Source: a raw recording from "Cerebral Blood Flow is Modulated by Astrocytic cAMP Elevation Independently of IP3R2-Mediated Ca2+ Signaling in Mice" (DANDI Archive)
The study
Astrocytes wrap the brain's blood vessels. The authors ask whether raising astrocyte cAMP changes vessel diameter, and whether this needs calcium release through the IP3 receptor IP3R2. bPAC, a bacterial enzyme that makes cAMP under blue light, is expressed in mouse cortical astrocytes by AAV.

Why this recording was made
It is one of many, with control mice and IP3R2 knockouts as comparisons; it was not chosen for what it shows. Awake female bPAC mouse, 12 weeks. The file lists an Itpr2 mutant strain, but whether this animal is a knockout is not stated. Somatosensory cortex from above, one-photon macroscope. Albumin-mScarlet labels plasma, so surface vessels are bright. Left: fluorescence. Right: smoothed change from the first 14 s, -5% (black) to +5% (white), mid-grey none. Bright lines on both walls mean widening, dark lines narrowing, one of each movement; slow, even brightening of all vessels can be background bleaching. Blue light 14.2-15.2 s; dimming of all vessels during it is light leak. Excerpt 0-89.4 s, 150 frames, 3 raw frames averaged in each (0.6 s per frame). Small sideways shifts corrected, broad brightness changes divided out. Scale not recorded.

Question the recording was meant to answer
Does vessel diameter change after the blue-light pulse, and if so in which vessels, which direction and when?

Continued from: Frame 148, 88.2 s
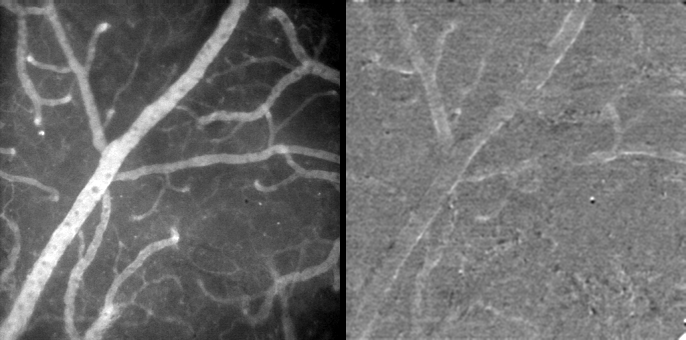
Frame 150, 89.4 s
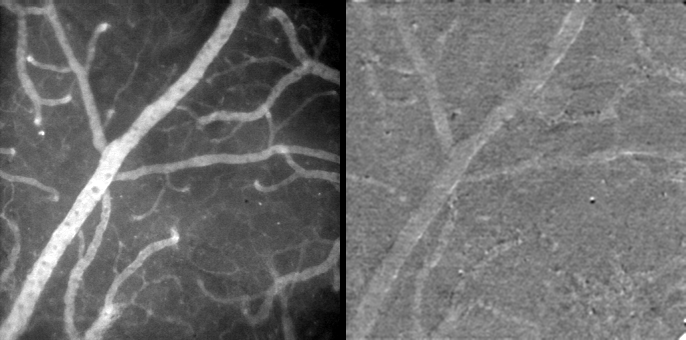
The latest swing in the connected trunk, side branch and vessel from above peaks at 88.8 s and is already subsiding at 89.4 s, so the excerpt ends without a held widening. At the peak the vessel from above is about 7% wide, the side branch 4% and the trunk 2%; one frame later they are at about 3%, 1.5% and under 1%. A shared rise and fall of both walls within about two seconds is a real change in calibre, best explained by passive venous filling and emptying, as in the swings before the light. Even lumen brightening left in the trunk is probably bleaching or plasma content.

The vessel beside the trunk's upper half brightens faintly but keeps its width and does not clearly oppose the others here.

Through 75 s after the pulse, no vessel shows a sustained diameter change that can be tied to the light. If astrocytic cAMP rose, its vascular effect was absent, later, or too small to separate from these fluctuations. Missing IP3R2 could explain that, but so could weak bPAC activation, and this recording cannot distinguish them.

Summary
In cortex generally, arteriolar smooth muscle actively sets vessel diameter, veins mostly follow pressure passively, and astrocyte endfeet wrap the vessels and can influence the muscle. Here only plasma is visible; astrocytes, cAMP and calcium are not measured. A wide trunk, probably a vein, and two tributaries swell and shrink together throughout, by a few percent within a few seconds, including before the light. Most other surface vessels do not share this, so these are real calibre changes of one vascular tree and not brain movement, although slow drift makes many wall lines one-sided. The tree widened from 13.2 s, before the blue light, peaked at 15.6 s (6 to 7% in the tributaries, about 2% in the trunk), was back by 16.8 s and undershot by 4 to 5% at 22.2 s. Narrowing recurred at 26.4, 31.8 and 40.8 to 41.4 s, with the trunk about 1% narrow on average from 20 to 43 s. The largest widening, about 11%, was in the vessel from above at 76.8 to 78.6 s and gone by 80.4 s; the side branch did not share it. A last swing was subsiding at 89.4 s. Passive venous filling and emptying is the likeliest cause.

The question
The movie answers partly. After the pulse, the probable veins widen for about a second and then narrow, but the widening began before the light and none of it lasts. In a second recording of this mouse the veins widened 8 to 11% with onset after the light, peaking about a second into or after the pulse, and in one of two control mice by 6 to 7% at about 17 to 18 s. A brief venous swelling therefore does not need bPAC and could be a reaction to the flash. Light delivered to the mouse brain can reach the retina and evoke behaviour (PMC4686123). Around running, pial arteries dilate fast by about 20% and veins by about 7% (PMC4181491); here no possible arteriole widened by more than about 2%. A slight narrowing (1 to 1.5%) of the tip-ended vessel near the lower trunk after about 42 s is mostly one wall near its tip, and slow drifts of that kind occur in a control. A small or delayed response cannot be excluded, nor one in arterioles, which were not identified with certainty. Without the genotype, proof of bPAC activation and more animals, this recording cannot say whether IP3R2 matters.

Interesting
Several dark, round spots stay in place in the lower trunk from 0.0 to 89.4 s, while dust on the camera slides past as the brain drifts. Flowing cells should have moved, so these could be leukocytes adhering to the vein wall, or cells lying above it. The largest spans about a third of the trunk's width, the others about a fifth, which may be large for single leukocytes. I am confident they persist, but unsure what they are. Leukocyte labelling with two-photon depth imaging would test this.

The trunk and its tributaries swing together while neighbouring vessels do not. This could be venous filling driven by pressure changes as the animal moves or strains. I have high confidence that the calibre changes are real, and moderate confidence that they are passive. One transient near 75 to 80 s also appears in this mouse's second recording and, at about 75 s, in one other bPAC mouse, but not in two controls; chance is possible with so few. Locomotion, respiration and pressure recordings, and more trials, would separate these.

The vessel beside the trunk's upper half brightens through its lumen for a second or two without widening, at 1.8, 16.8, 39.0, 66.6 and 84.6 s, often together with a vessel on the far side of the trunk. This could be changing red-cell content in a shared arterial tree. I have low confidence, because focus could contribute. Labelled red cells, flow direction and an arterial marker would test it.

